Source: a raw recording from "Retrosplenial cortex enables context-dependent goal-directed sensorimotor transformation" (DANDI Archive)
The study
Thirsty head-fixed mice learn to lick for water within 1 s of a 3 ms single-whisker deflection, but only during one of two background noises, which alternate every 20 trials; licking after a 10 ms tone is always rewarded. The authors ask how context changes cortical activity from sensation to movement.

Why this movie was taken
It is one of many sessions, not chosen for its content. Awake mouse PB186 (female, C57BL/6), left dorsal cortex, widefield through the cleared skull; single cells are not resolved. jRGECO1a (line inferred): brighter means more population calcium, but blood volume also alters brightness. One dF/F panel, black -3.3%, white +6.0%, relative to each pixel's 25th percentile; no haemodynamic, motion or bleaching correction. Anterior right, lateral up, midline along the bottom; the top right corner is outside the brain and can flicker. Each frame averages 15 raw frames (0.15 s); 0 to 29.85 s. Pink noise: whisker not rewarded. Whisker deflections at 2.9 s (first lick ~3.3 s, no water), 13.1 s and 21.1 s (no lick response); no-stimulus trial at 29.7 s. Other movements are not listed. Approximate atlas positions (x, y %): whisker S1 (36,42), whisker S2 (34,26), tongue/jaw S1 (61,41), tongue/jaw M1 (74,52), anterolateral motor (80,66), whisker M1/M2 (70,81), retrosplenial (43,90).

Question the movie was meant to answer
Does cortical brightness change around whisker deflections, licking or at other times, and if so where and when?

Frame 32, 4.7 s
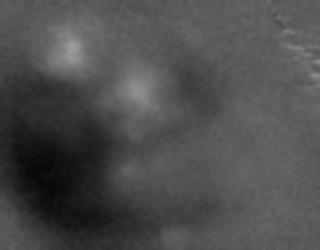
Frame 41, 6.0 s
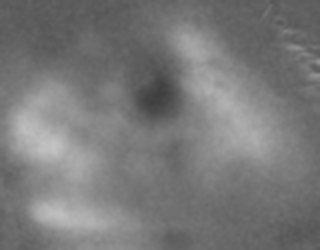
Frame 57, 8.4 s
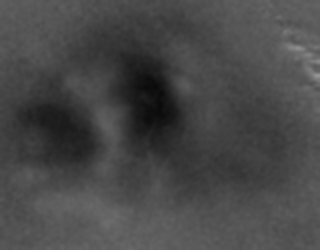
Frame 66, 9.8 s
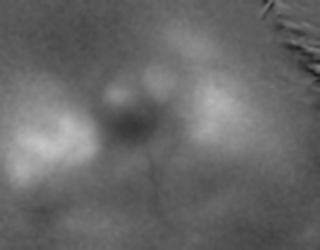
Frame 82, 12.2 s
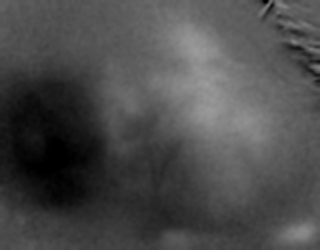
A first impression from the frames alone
The spread around the lick closely resembles patterns that arise with no listed event. Frames: at 3.3 s (lick) and 16.2 s (nothing listed) the same three parts are active together: a strong medial limb or trunk focus, a small focus beside tongue/jaw S1, and a curved frontal band, with whisker S1 relatively spared. At 25.5 s the limb focus and a weaker arc return. The tissue edge shifts in these episodes. Inference: this is a stereotyped movement or arousal motif that a whisker touch can trigger but does not define, so part of what looks like sensory-to-motor spread may be this motif. It bears directly on the study's question.

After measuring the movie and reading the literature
Licking map also appears during unlisted movements
The pattern of cortical activity that followed a whisker touch and an unrewarded lick reappeared closely in two of three later moments when edge shifts suggested movement but no event was listed, although those moments may have included unlisted licks.

When this mouse licked after an unrewarded whisker touch, much of its dorsal cortex brightened: a strong medial focus, a small spot beside tongue/jaw S1 and a frontal arc. The first reader saw nearly the same map at 16.2 s with nothing listed. The pixels bear this out: r=0.86, and 0.81-0.84 for a third episode near 25.2 s. Smoothness-matched random maps never exceeded 0.72; other windows reached at most 0.56.

What cannot be tested comes first. There is no video and no complete lick record. The unlisted episodes may be licks, which were allowed then. The tdTomato clips contain no lick. Cause, body part and arousal are therefore untested.

Edge-texture shifts gave an indirect movement marker chosen without looking at cortex. In the main movie, 2 of 3 unlisted shifts match the lick map better than any quiet window. Over four jRGECO1a movies the count is 9 of 13 (three mice; one session judged with the main movie's lick map), beyond circular shifts in each movie. In two tdTomato movies it is 0 of 10, so ordinary motion or blood change is an unlikely main source. Four of 13 events fail, and in PB173 unlisted maps resemble licks only at 0.52-0.65, against 0.95 between licks.

Touch contributes something separate. A whisker S1 focus follows the touches at 3.0, 13.2 and, weakly, 21.15 s and is absent in the unlisted episodes, although similar S1 rises occur at other times. The 21.1 s touch, without edge shift, lacks the motif. The 13.2 s touch, with the largest edge shift and no lick response, gives conflicting results: no motif after subtracting pre-event frames, but r=0.53-0.58 otherwise.

The pattern is also less special than it looks. Three common patterns from quiet frames carry 94% of the lick map's variance. With pre-event frames subtracted, lick and unlisted maps share 56% of variance, against 87% between the two unlisted maps. I read it as strong recruitment of ordinary sensorimotor patterns around movement, not a fixed motif. Averaging 15 raw frames blends touch, movement and lick onset; it cannot by itself make distant episodes alike.

The paper is not overturned. Its context comparison uses the first 120 ms, largely before jaw opening, checks face movement, and suggests that its first principal component reflects late movement. The same laboratory, in PMC8285666, attributed widespread activity between touch and lick, limb/trunk areas included, largely to movement. What remains new is the single-event match in a few short clips: real, but mostly a further example of known biology. Lick times and body video would decide whether a non-lick movement produces the same map.

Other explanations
1. Unlisted licks or mouth movements at 15.75 and 24.9 s (about 45%; a special case of the main explanation). For: only responses to trials are listed; the small focus lies near tongue/jaw S1; intertrial intervals are 6-10 s with only the final 2-5 s lick-free, so licks there were allowed; PB175 15.75-15.9 s equals its lick map (0.95). Against: PB173 unlisted maps differ from its lick maps. Lick times would decide it.
2. Motion or blood artefact as the main source (about 7%). For: no correction; edges shift, vessels and the midline spot change; tdTomato clips have no lick and other mice. Against: broad foci rather than edge pairs; onset within about one frame; 0 of 10 tdTomato edge-shift events match; the largest edge shift, 13.2 s, matches only weakly. Small contributions are not excluded.
3. Touch-specific sensory spread as the main source (about 5%). For: it follows touch by about 0.2 s; the residual includes whisker S1. Against: a close map arises without a listed touch, and a touch without edge shift lacks it.
4. General arousal or a common network pattern, not a specific movement (about 12%). For: global mean rises 2-3%; 94% of the lick map lies in three ordinary quiet patterns. Against: timing with edge shifts; quiet windows do not reach the match in the main movie; the late global rise matches less well (0.67).

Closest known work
Nearest, PMC8285666 (opened by keyword passages): same laboratory, whisker detection with delayed licking. Widespread delay activity, including limb/trunk areas, is largely ascribed to preparatory movements and becomes focal in ALM in quiet trials. Same: widespread signal between touch and lick is largely movement. Left as new: only the single-event match between a lick map and episodes outside trials, in a few short clips.
PMC8324299 (opened by passages): focal stimulus signals for about 100 ms, then widespread activity only if the mouse moves; the discussion mentions postural adjustments and fidgeting. Differs: visual task, wheel.
PMC7332290 (opened by passages): correlates cortical pixels with tongue, whisker and hindlimb video; a network around limb and facial cortex extends into frontal areas. Differs: no template match between task and spontaneous events in the passages read.
PMC6510533 (abstract only): ongoing bilateral activity largely explains variability of evoked responses.
PMC11136495 (abstract only): movements, state and a repertoire of activation motifs.

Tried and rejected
Eight-frame sequence matching gave 0.58 and 0.54: maps repeat better than their detailed time course. The rise at 29.6-29.9 s matches less well (0.67) and coincides with a no-stimulus trial. The 13.2 s touch as a further occurrence: conflicting, see the explanation. Fine-scale in-brain change as a motion proxy tracked the corner poorly (r=0.16), so the corner was used. Lick rhythm cannot be tested at 0.15 s. The panels in a check were partly chosen by template match and favour resemblance; checks select by edge shift instead. In PB173 a quiet window matched the main 15.9 s map at 0.73. tdTomato quiet windows reach 0.53 with the main lick map and up to 0.64 with the PB175 map, so moderate matches mean little. In the second PB186 session the unlisted-episode map matched less (0.46-0.59) than the lick map (0.74-0.87), and the edge shift at 9.45 s only reached 0.20.
Processing: subtracting a constant per pixel cannot create repeated maps; averaging 15 raw frames hides order within 0.15 s and blends touch, movement and lick onset. The 30 s excerpt was not chosen for content but contains one lick trial, so rates cannot be estimated.

